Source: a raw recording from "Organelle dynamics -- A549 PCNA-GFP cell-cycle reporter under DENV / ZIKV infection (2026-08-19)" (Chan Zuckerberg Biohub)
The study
Live A549 human lung adenocarcinoma cells, endogenously tagged with PCNA-GFP, a cell-cycle reporter that marks DNA replication foci in S phase, were left uninfected (well B2) or given Dengue (B3) or Zika virus (B4) at MOI 5, with 70,000 cells seeded per well. They were imaged in 3D on the mantis correlative label-free and light-sheet microscope.

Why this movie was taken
It is one of 25 Zika fields (well B4) in a collection pairing an organelle or cell-cycle marker with label-free imaging during infection; it was not chosen for what it shows. Left panel: PCNA-GFP (white), a projection that may not span the cells' whole depth, reduced in size, gamma 0.55; the brightest parts can saturate. Right panel: label-free phase of the same field, one plane. 67 frames, 30 min apart, from 5 h to 38 h after infection; 0.227 µm per pixel. Contrast is fixed and shared with the other movies. No correction for bleaching, drift or focus. No channel reports which cells are infected. Fields of one well can overlap, so they are not independent replicates.

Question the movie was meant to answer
In a well given Zika virus, what happens over time to PCNA signal and its pattern in the nuclei, and to cell number, division and shape, if anything changes?

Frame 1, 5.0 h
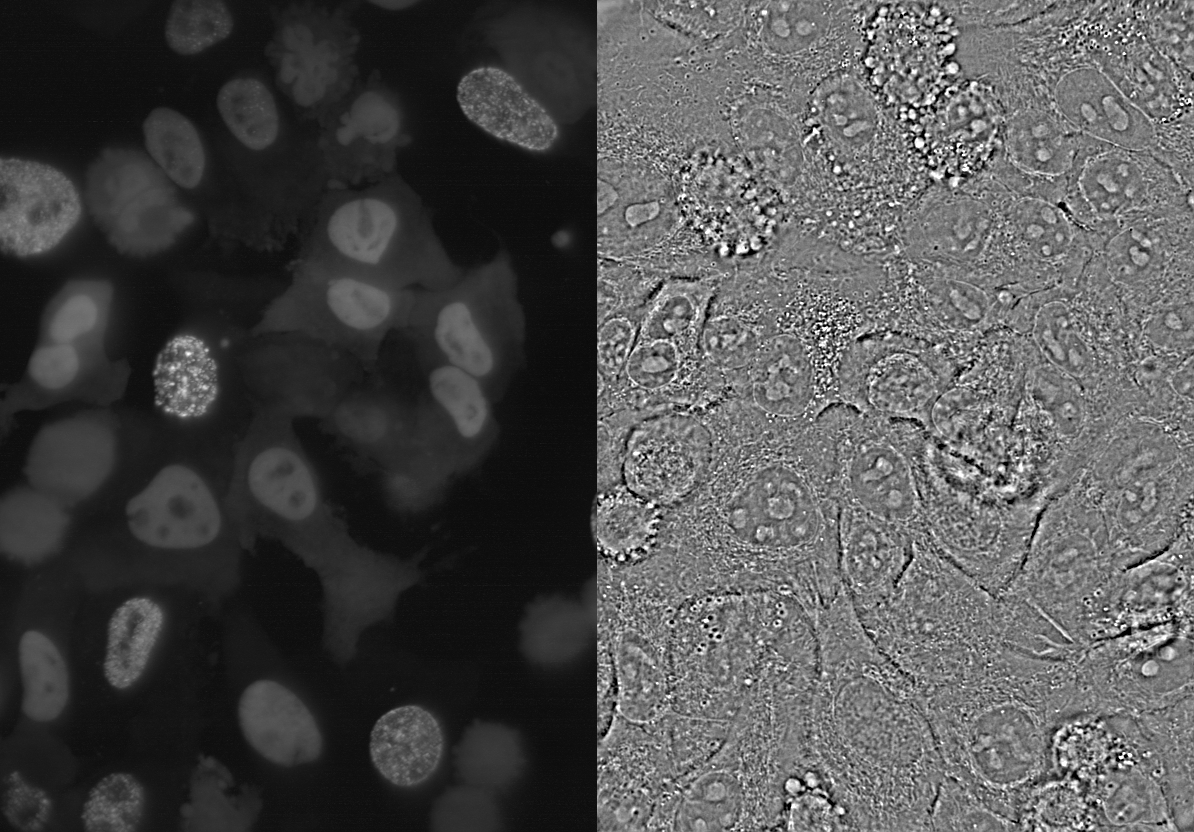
These A549 lung epithelial cells carry PCNA-GFP, the sliding clamp that tethers DNA polymerase at replication forks. PCNA is spread through the nucleoplasm in G1 and G2, gathers into foci in S phase, and disperses through the cell when the nuclear envelope opens at mitosis. Zika virus copies its RNA on ER membranes in the cytoplasm, but its NS5 protein also enters the nucleus in other work (PMC6953166), so it could act on these nuclei directly or through host signalling, stress or death. The movie asks whether cycling, division and survival change.

At 5 h the population is cycling asynchronously. Several nuclei are replicating DNA: some are filled with fine foci, as in early S, while one has coarser, brighter foci, suggesting a later stage. Others hold smooth PCNA with dark nucleoli, so they are in G1 or G2, which this marker alone cannot separate. Closely paired, smooth nuclei with appreciable cytoplasmic PCNA are probably sister cells in early G1.

Most cells are spread in a near-continuous layer, with clear nuclei and nucleoli in phase. A few are rounded or covered in blebs, with blurred, diffuse PCNA. Two of these lie as touching pairs, as cells that have just divided do; the others may be loosely attached or dying, which one frame cannot decide. None can be attributed to Zika, since infected cells are unmarked.

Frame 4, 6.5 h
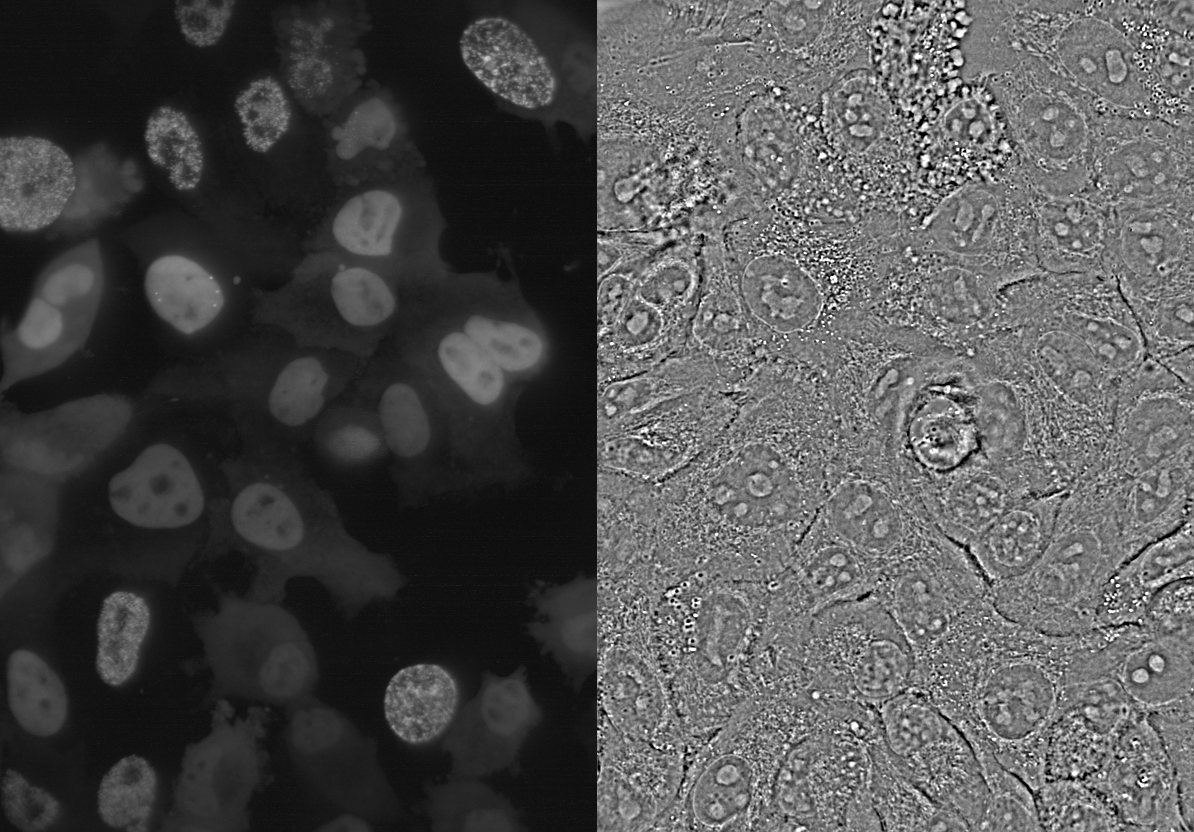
The population keeps cycling. The late-S cell is finishing its genome: its PCNA clusters into larger foci at 5.5 h, keeps only scattered large ones at 6.0 h, and is nearly smooth by 6.5 h with a few last spots, as clamps come off the last late-replicating DNA. Two smooth nuclei fill with foci from 5.5 h, so they were in G1 and have entered S. A large smooth nucleus was in G2: its cell rounds with dispersed PCNA at 5.5 h and has split in two by 6.0 h, with dim PCNA already back in the daughter nuclei by 6.5 h. Another likely sister pair regains nuclear PCNA, consistent with re-import.

Several rounded or blebbing cells have since spread, as cells reattaching or leaving mitosis do. Some phase nuclei, including a freshly divided pair, lack detectable PCNA-GFP, so the reporter misses part of the population. Nothing yet suggests a Zika-induced block.

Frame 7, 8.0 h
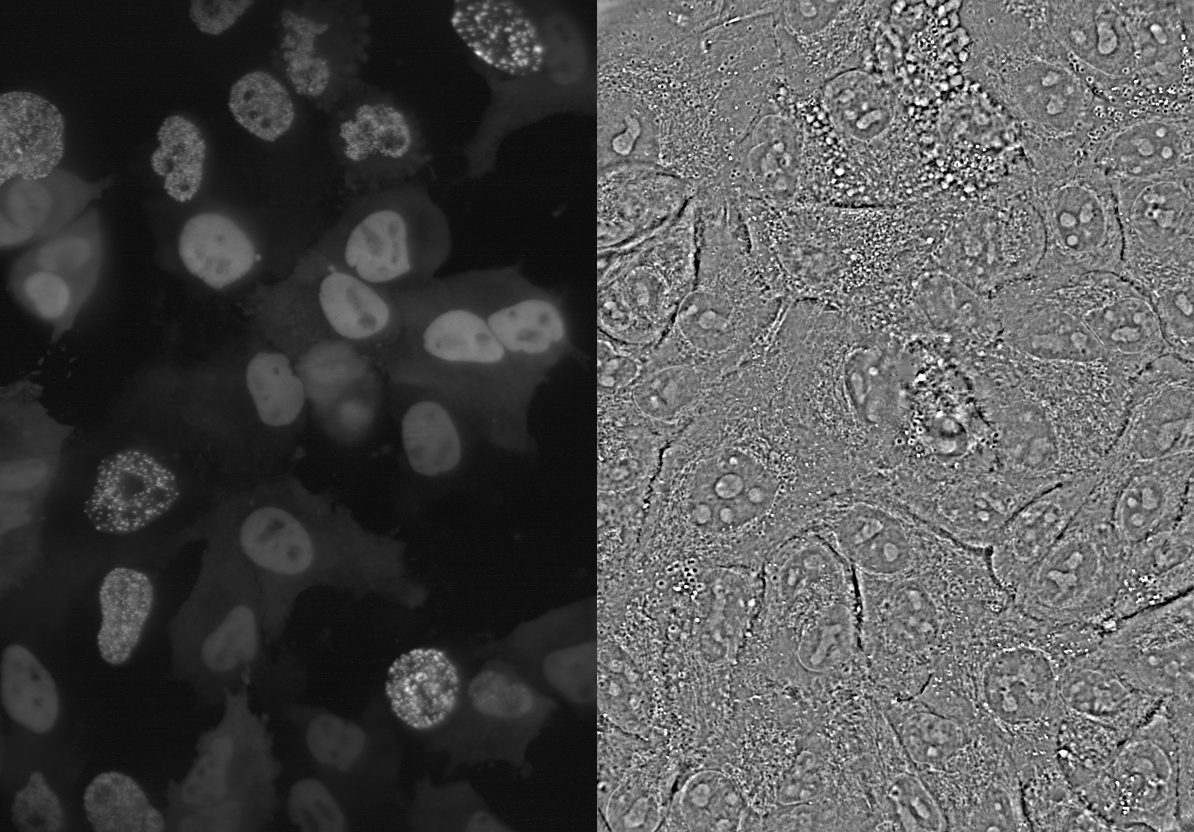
Cells keep crossing from G1 into S. The large nucleus that was smooth with sharp nucleoli shows a few sparse foci at 7.5 h and is full of bright ones by 8.0 h, while its diffuse PCNA falls, as expected when a free pool is loaded onto newly fired replication forks. Another nucleus, in a granular, bleb-edged cell, goes from smooth to focal between 6.5 and 7.0 h, so that surface texture does not by itself mean the cell is failing.

Further along S, two nuclei coarsen from fine to larger foci, consistent with moving from early euchromatic replication toward later domains. The earlier late-S cell loses its last small foci by 7.5 h and is now in G2.

One blebbing cell flattens and reveals a nucleus, supporting reattachment or mitotic exit. The central rounded cell instead turns granular with blurred PCNA, so its fate is unclear. No clear mitosis or Zika effect is visible.

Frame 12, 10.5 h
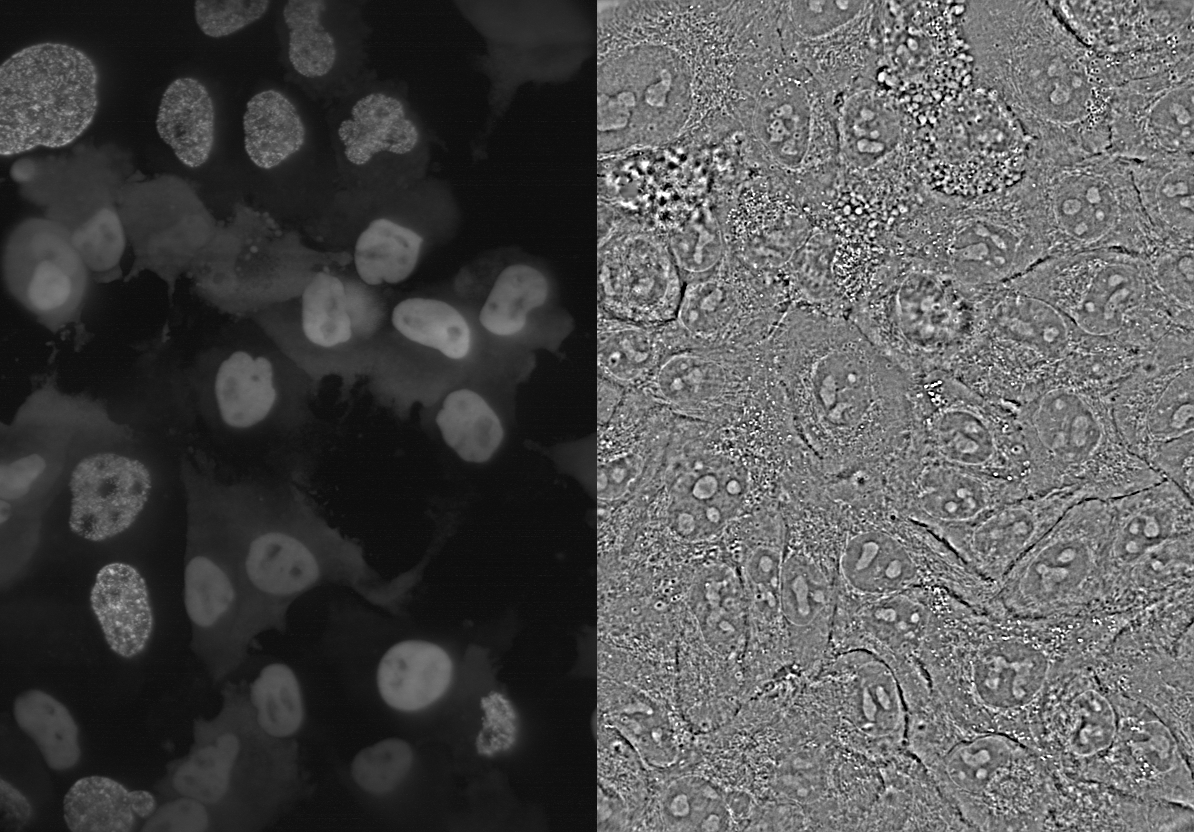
The population keeps completing the cycle. A cell with a smooth nucleus at 8.0 h rounds up by 8.5 h with PCNA throughout the cell, as expected after nuclear envelope breakdown, so it was in G2. By 9.0 h it is two daughters joined at a narrow waist, which then spread and move apart. Their PCNA is still not concentrated in nuclei at 10.5 h, so re-import or rebuilding of the nuclear pool is slow.

Two other cells finish replication: the upper-edge one loses its coarse foci by 8.5 h, while the lower one gathers PCNA into a few large foci at 9.0 h and is nearly smooth by 9.5 h. The upper cell disperses its PCNA by 10.5 h, probably entering mitosis.

A small nucleus beside the lower cell enters S and turns irregular and compact. At the left edge, a cell probably dies: between 9.5 and 10.0 h it turns coarsely granular in phase as its lobed nucleus shrinks. Just below, a cell with PCNA-rich cytoplasm rounds up by 9.0 h around a compact bright nucleus, without dispersing it. The central cell stays rounded and unresolved. None of this can be assigned to Zika.

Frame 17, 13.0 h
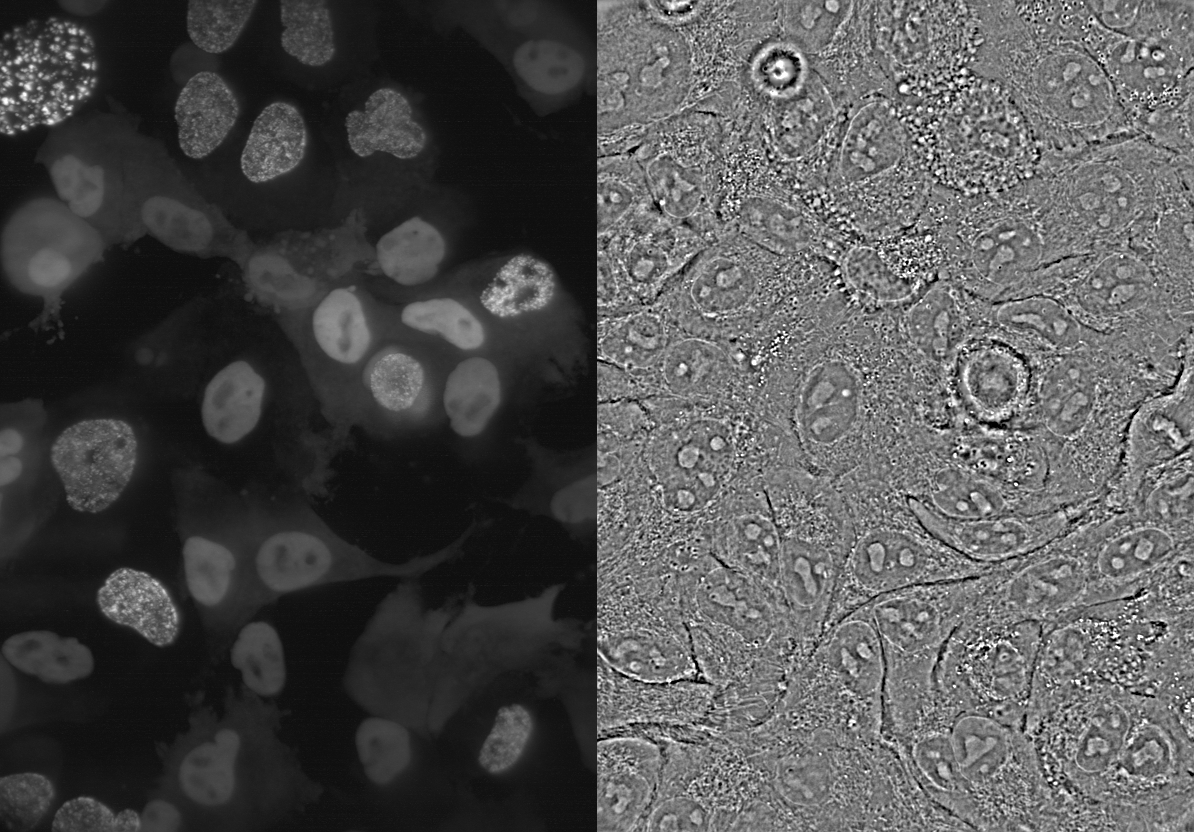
Cells are still leaving G2, dividing and starting replication. The lower cell, smooth since 9.5 h, keeps nuclear PCNA through 11.0 h, then rounds with PCNA throughout the cell and a probable metaphase plate in phase at 11.5 h. It is two daughters by 12.0 h, so its G2 lasted about 2 h. They spread by 13.0 h without visibly concentrated nuclear PCNA. The earlier sister pair now shows modest nuclear PCNA, about 4 h after division, consistent with gradual re-import or resynthesis. The upper-right cell that dispersed its PCNA at 10.5 h again has a smooth, concentrated nucleus by 12.5–13.0 h.

The large upper-left nucleus moves toward late S as fine foci merge into sparse, bright ones. A smooth nucleus abruptly gains coarse foci at 12.0 h and keeps them, so it has entered S.

The small irregular nucleus becomes a smoother oval while still replicating, so its deformation was transient. The left-edge granular mass breaks into round bodies and clears, supporting death. A rounded central cell shows a compact, focal nucleus, but its identity is uncertain. No Zika-specific block is evident.

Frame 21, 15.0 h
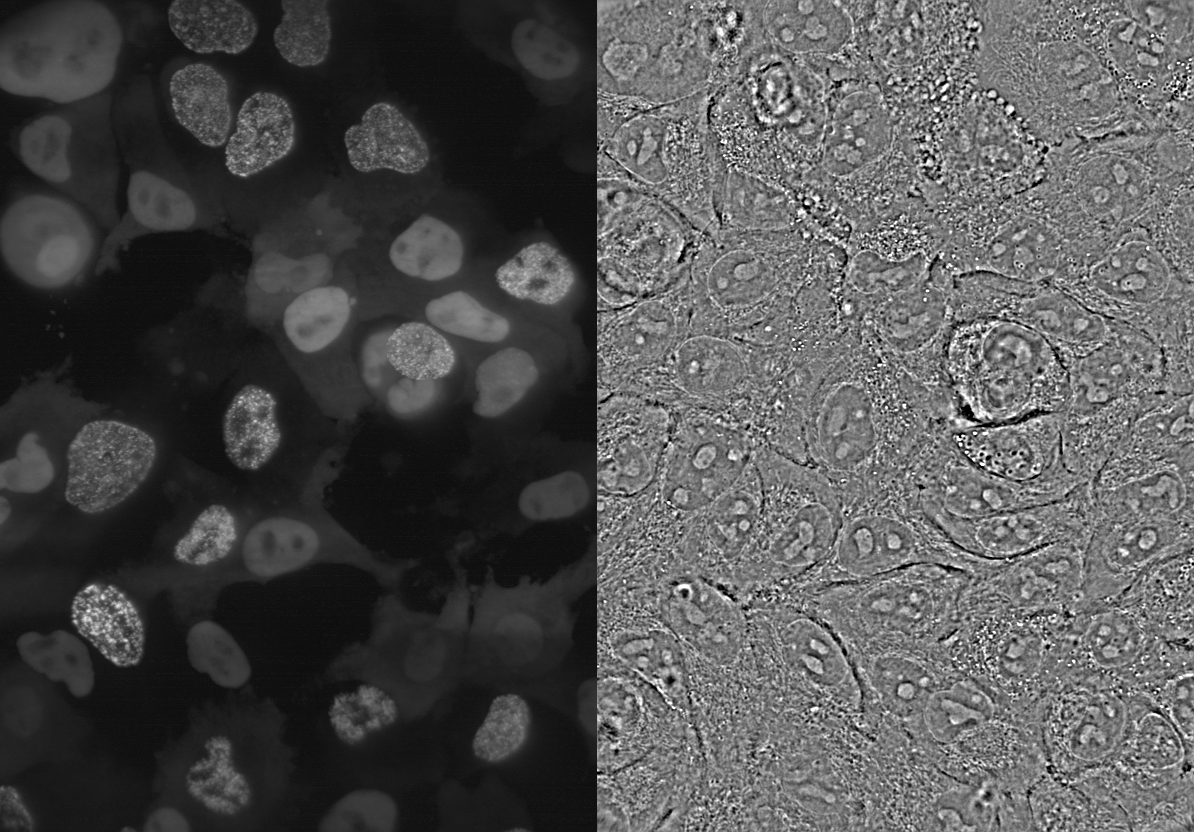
A wave of cells crosses from G1 into S. Four smooth nuclei load PCNA onto new replication sites: the left one of the lower-middle pair and the irregular one near the lower edge by 14.0 h, another nearby by 14.5 h, and the central oval between 14.5 and 15.0 h. Each starts with conspicuous foci while diffuse PCNA falls. The nucleus that did this at 12.0 h now carries finer, more widespread foci, as more of its genome becomes active in replication.

The large upper-left nucleus sheds all but a few of its late-S foci by 13.5 h and is then smooth, consistent with G2. A lower-left nucleus coarsens its foci, moving later in S.

The lower cell's daughters begin to show faint nuclear PCNA about 2–3 h after division. The compact central nucleus enlarges while replicating beside smooth lobes; these differing states suggest overlapping cells, though the projection leaves this uncertain. A cell cut by the left edge is round with PCNA throughout at 14.0 h, probably in mitosis. No Zika-induced S-entry block is evident.

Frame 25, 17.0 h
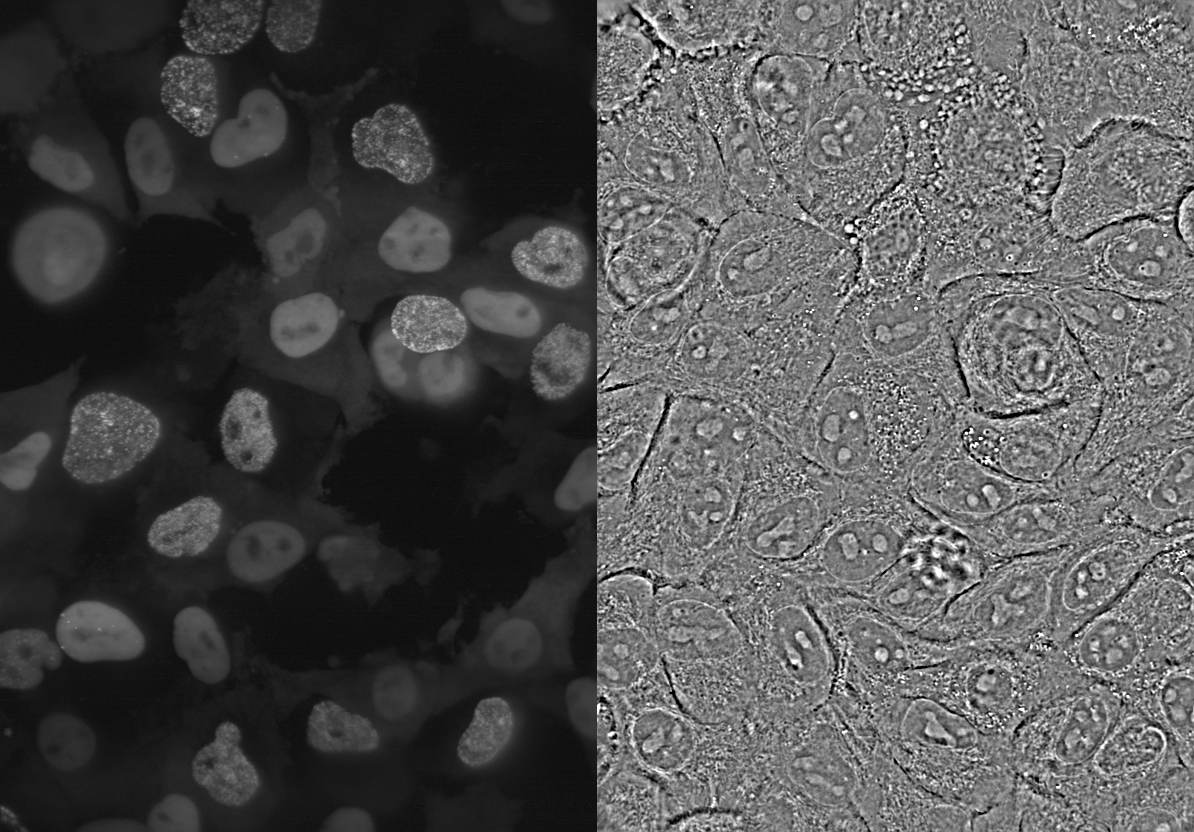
Cells are now leaving S phase as others enter it, so replication still runs to completion 17 h after infection. Two nuclei finish together: the right one of the upper pair and the lower-left one. They gather PCNA into larger foci by 16.0 h; the lower-left nucleus is nearly smooth by 16.5 h, while the upper one keeps a few foci then and is nearly smooth at 17.0 h, 11.5 h after it entered S. The final loss of foci is quick, consistent with clamps being unloaded into a diffuse pool as the last domains finish.

A smooth nucleus at the right edge loads coarse foci by 15.5 h, which then become finer and more widespread. The lobed left-edge nucleus gains foci by 17.0 h.

The large upper-left cell enters mitosis about 3 h after losing its S-phase foci: by 16.5 h its PCNA is dispersed and a metaphase plate shows in phase, and by 17.0 h it appears to be two rounded daughters at the corner of the field. Another cell, at upper right and without clear PCNA-GFP, also has a plate at 16.5 h.

The lower cell's daughters keep gaining nuclear PCNA. A granular, bubbly body appears among the lower-central cells at 17.0 h, possibly dying or settled debris. A Zika-specific block is still not evident.

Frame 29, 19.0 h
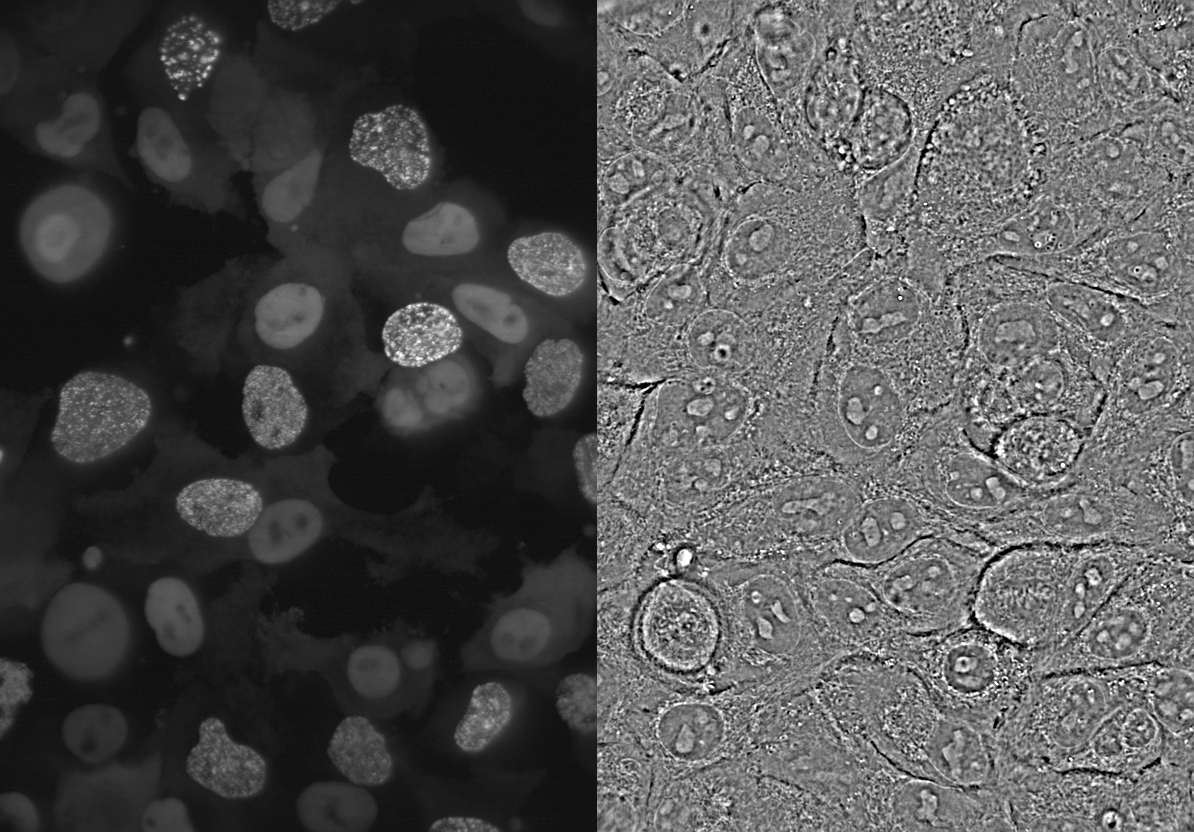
Cells that finished replication in the last interval are now dividing, so the G2-to-mitosis step still works 19 h after infection. The upper cell, nearly smooth at 17.0 h, disperses its PCNA by 18.0 h, when the nuclear envelope must have opened, and is two granular daughters by 18.5 h. Its G2 was only about an hour. The lower-left cell stays smooth through 18.5 h, then at 19.0 h is round with PCNA excluded from a central bar, consistent with metaphase chromosomes. Another cell, without clear PCNA-GFP, shows a probable plate in phase.

Replication continues elsewhere: a left-edge nucleus gains coarse foci by 18.0 h, and the upper one beside the dividing cell gathers its foci into larger ones, moving later in S.

The round cell on the left has been rounded since about 9 h and still holds a compact, PCNA-rich nucleus in PCNA-rich cytoplasm. PCNA would be dispersed in metaphase, so this is not a mitotic delay; the cell is probably thick or loosely attached, or lies over or inside another. The bubbly body is gone by 17.5 h, favouring loose debris.

